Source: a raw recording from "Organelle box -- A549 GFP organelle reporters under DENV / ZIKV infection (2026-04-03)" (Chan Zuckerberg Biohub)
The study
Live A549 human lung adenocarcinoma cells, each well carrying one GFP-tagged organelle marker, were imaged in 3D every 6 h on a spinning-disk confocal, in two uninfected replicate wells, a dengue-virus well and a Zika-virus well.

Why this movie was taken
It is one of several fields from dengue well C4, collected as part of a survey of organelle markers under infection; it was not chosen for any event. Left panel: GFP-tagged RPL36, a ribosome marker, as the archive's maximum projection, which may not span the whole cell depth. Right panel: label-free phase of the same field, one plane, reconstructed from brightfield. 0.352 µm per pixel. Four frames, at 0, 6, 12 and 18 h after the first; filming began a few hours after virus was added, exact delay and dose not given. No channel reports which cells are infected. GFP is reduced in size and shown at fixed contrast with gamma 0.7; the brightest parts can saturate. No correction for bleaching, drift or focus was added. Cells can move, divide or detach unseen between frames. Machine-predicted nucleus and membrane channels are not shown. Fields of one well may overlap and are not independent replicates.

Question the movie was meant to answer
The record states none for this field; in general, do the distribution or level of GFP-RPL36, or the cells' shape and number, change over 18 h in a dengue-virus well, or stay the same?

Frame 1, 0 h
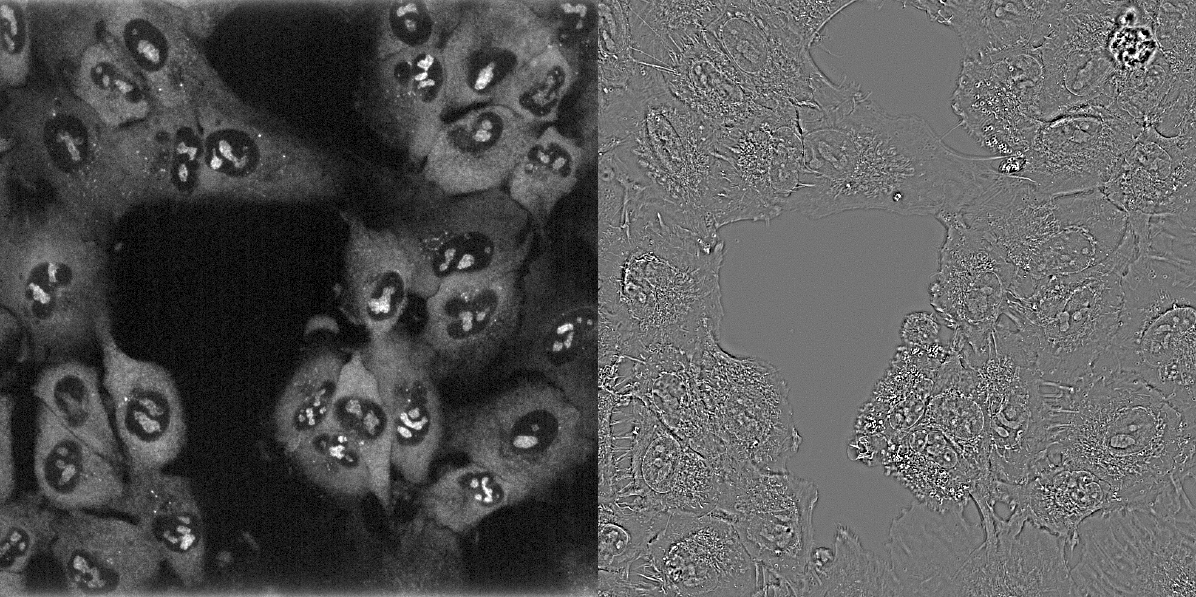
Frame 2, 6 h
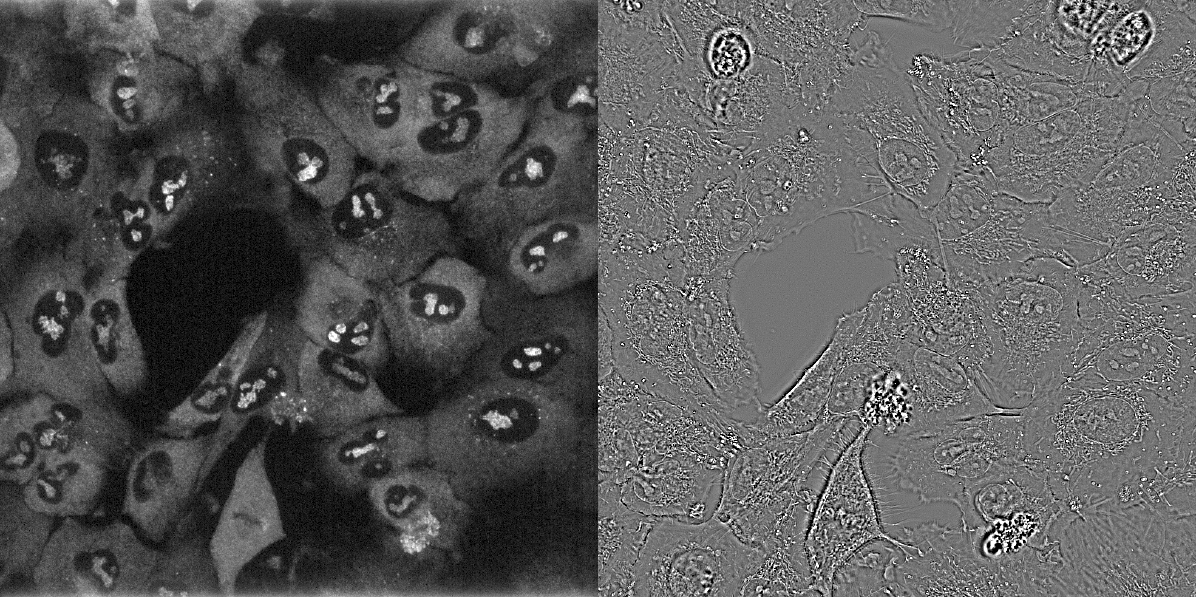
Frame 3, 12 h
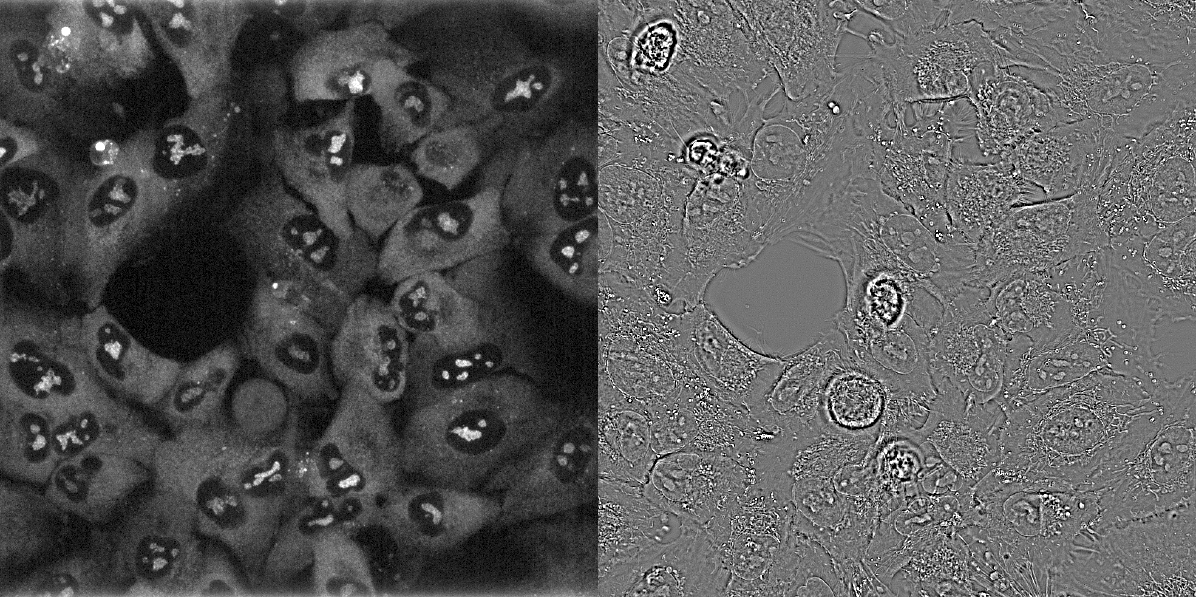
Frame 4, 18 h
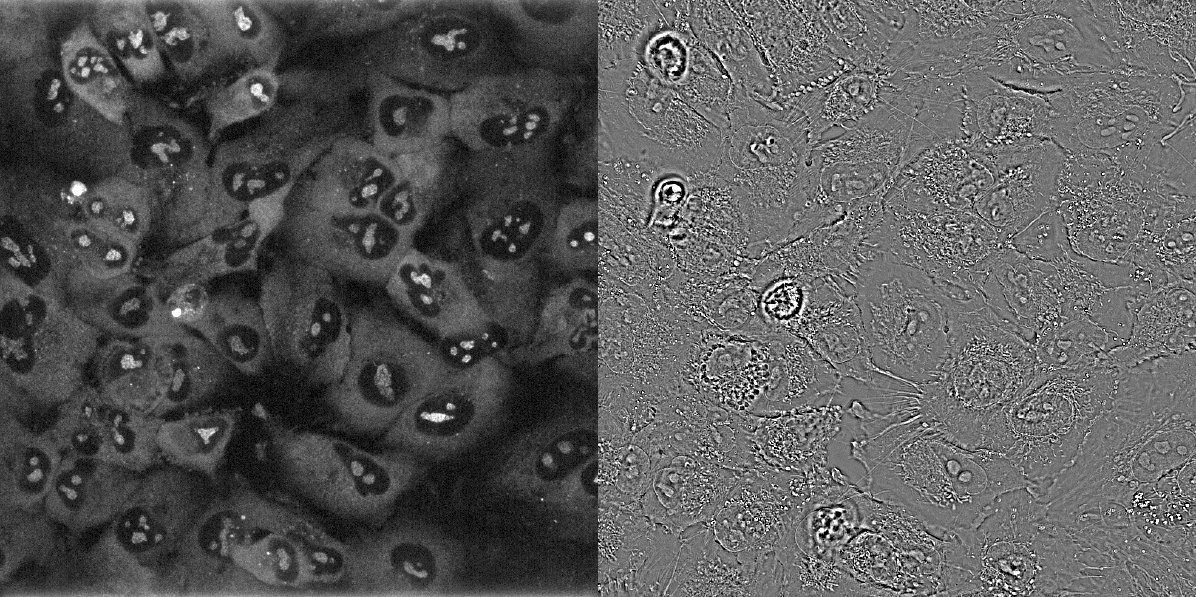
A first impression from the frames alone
One cell packs its perinuclear cytoplasm with round vacuole-like inclusions while keeping bright nucleoli. Seen: a ring of round inclusions about 2 µm across fills the perinuclear cytoplasm in phase, and a mottled, RPL36-poor patch appears beside the nucleus at about the same place. Context from the notes: sibling dengue fields contain strongly vacuolated cells that exclude RPL36, and three uninfected fields do not. Established: the related Zika virus can make ER-derived vacuoles. Inference: this may be an early or mild stage of vacuolation in an infected cell whose nucleolar ribosome assembly still looks normal. Lipid droplets, swollen lysosomes and stress remain alternatives. The compact group was also coarsely granular at 0 h, so granularity alone is not infection-specific.

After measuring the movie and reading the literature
One dengue-well cell is full of vacuoles
At 18 hours one attached cell in a dengue-exposed well is packed around its nucleus with dozens of dark, probably fluid-filled bubbles up to about 2 µm wide while its nucleolus looks intact, but sparser versions occur in uninfected cells and nothing shows that this cell is infected.

First, what is missing. The claim of infection needs a viral marker, an organelle marker and a blinded count over replicate wells; none can be run here. The claim of an early stage needs a followed cell; none could be followed. The ribosome-exclusion test was run and came out non-specific.

Seen: one cell, in one of six movies. At 18 h, left of centre, a flat attached A549 cell has its perinuclear cytoplasm packed with round inclusions, dark in the phase reconstruction. About 40 dark cores lie about 2.4 µm apart; dark centres are typically 1.1 µm wide, the largest tenth 1.7 µm or more. Its nucleolus is bright and compact; 'normal ribosome assembly' goes beyond what brightness shows.

Dark centres, where nucleoli and blebs are bright, suggest fluid rather than lipid. That is inference. Phase is a single reconstructed plane whose sign can change with focus; adjacent cells in that plane lack the pattern, so a whole-field fault is unlikely. GFP is a maximum projection, which can hide or blur small ribosome-free holes, and overlap of neighbouring cells could itself produce mottling.

Against the first reader: the patch beside the nucleus is not poorer in RPL36 than the rest of the cell or the left neighbour. Phase and GFP grains agree modestly (r = 0.29), but another granular cell in the frame gives 0.29 and an uninfected cell 0.28; the core-centred dip has p = 0.07.

Infection: each of two other virus movies has one giant-vacuole cell at 18 h, none of three uninfected movies does. The target's 20 µm window holds 27 dark cores; uninfected fields reach at most 16 at 18 h. Yet uninfected fields reach 25 earlier in a rounded cell, and two of three uninfected movies hold a milder perinuclear vacuolated or coarse-granular cell. The dense form itself was not clearly found in the other dengue or the Zika movie. Virus fields are more crowded with more dead bodies, and fields of one well are not replicates.

The record has no paper. The nearest paper opened is a review of Zika-induced ER vacuolation; dengue-exposed monocytes vacuolate, as do some mock cells. What remains new is only a label-free sighting of one such A549 cell in a dengue well.

Verdict: one vacuolated cell is shown. Organelle origin, RPL36 exclusion, infection and 'early stage' are untested or unsupported.

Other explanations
Causes of the vacuoles (overlapping). 1) Ordinary endolysosomal or macropinocytic vacuolation, stress or crowding unrelated to infection, about 50%. For: the uninfected2_4 binucleate cell has discrete dark perinuclear vacuoles at 12-18 h (10 >=1.4 µm in its window against 20 in the target's) and uninfected2_7 a granular patch at 18 h (7). Against: the target is denser. 2) Early flavivirus ER vacuolation, about 20%. For: known for Zika. Against: no ER or viral marker, no transition seen. 3) Lipid droplets, about 10%. Against: expected bright here, not dark. 4) Debris uptake or early death, about 10%. For: refractile bodies nearby. Against: flat cell, nucleus and nucleolus intact. 5) Focus or reconstruction artefact, about 10%. For: single plane, sign can flip. Against: adjacent cells in the same plane lack it.

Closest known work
Nearest opened: PMC6971992, a review stating that Zika produces extensive ER-derived cytoplasmic vacuoles ending in paraptosis-like death. Same: flavivirus, cytoplasmic vacuoles. Differs: Zika, organelle identified, infection known. It cites Monel 2017 (PMC5470047), which could not be opened. PMC7508361 (opened): Zika-infected human myoblasts, strong vacuolation at 48 h by EM; differs in virus and cell. PMC8121593 (opened): dengue-exposed blood monocytes vacuolated in 82.5% against 24% of mock at 24 h; same in that mock cells vacuolate too, differs in cell type and in lack of released virus. PMC6249643 (opened): label-free holotomography of other viruses; no vacuole passage matched. PMC12120016 (opened): virus-infection virtual staining; no dengue or vacuole match. PMC9555206 (opened; abstract): Zika vacuoles in neural progenitors. PMC9267113 and PMC3966871 (abstracts only): drug-induced methuosis in A549; dengue-infected A549 proteomics. Left as new: only a label-free sighting of one vacuolated A549 cell in a dengue well.

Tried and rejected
RPL36 exclusion from the vacuoles: rejected as evidence, since granular and uninfected cytoplasm gives a similar phase-GFP correlation. Whole-field dark-core density: not used, as dead or rounded cells, edges and crowding dominate it; masking removed little, and the uninfected fields reach 5.2-6.7 per 1000 µm² at 0-6 h, overlapping the virus fields. Registration: phase and GFP shifts disagreed, so the cell was not tracked. Automatic nuclear count: over-counts. Lipid droplets disfavoured by dark contrast. Early-stage sequence: unshown. No formal blinded count was made.

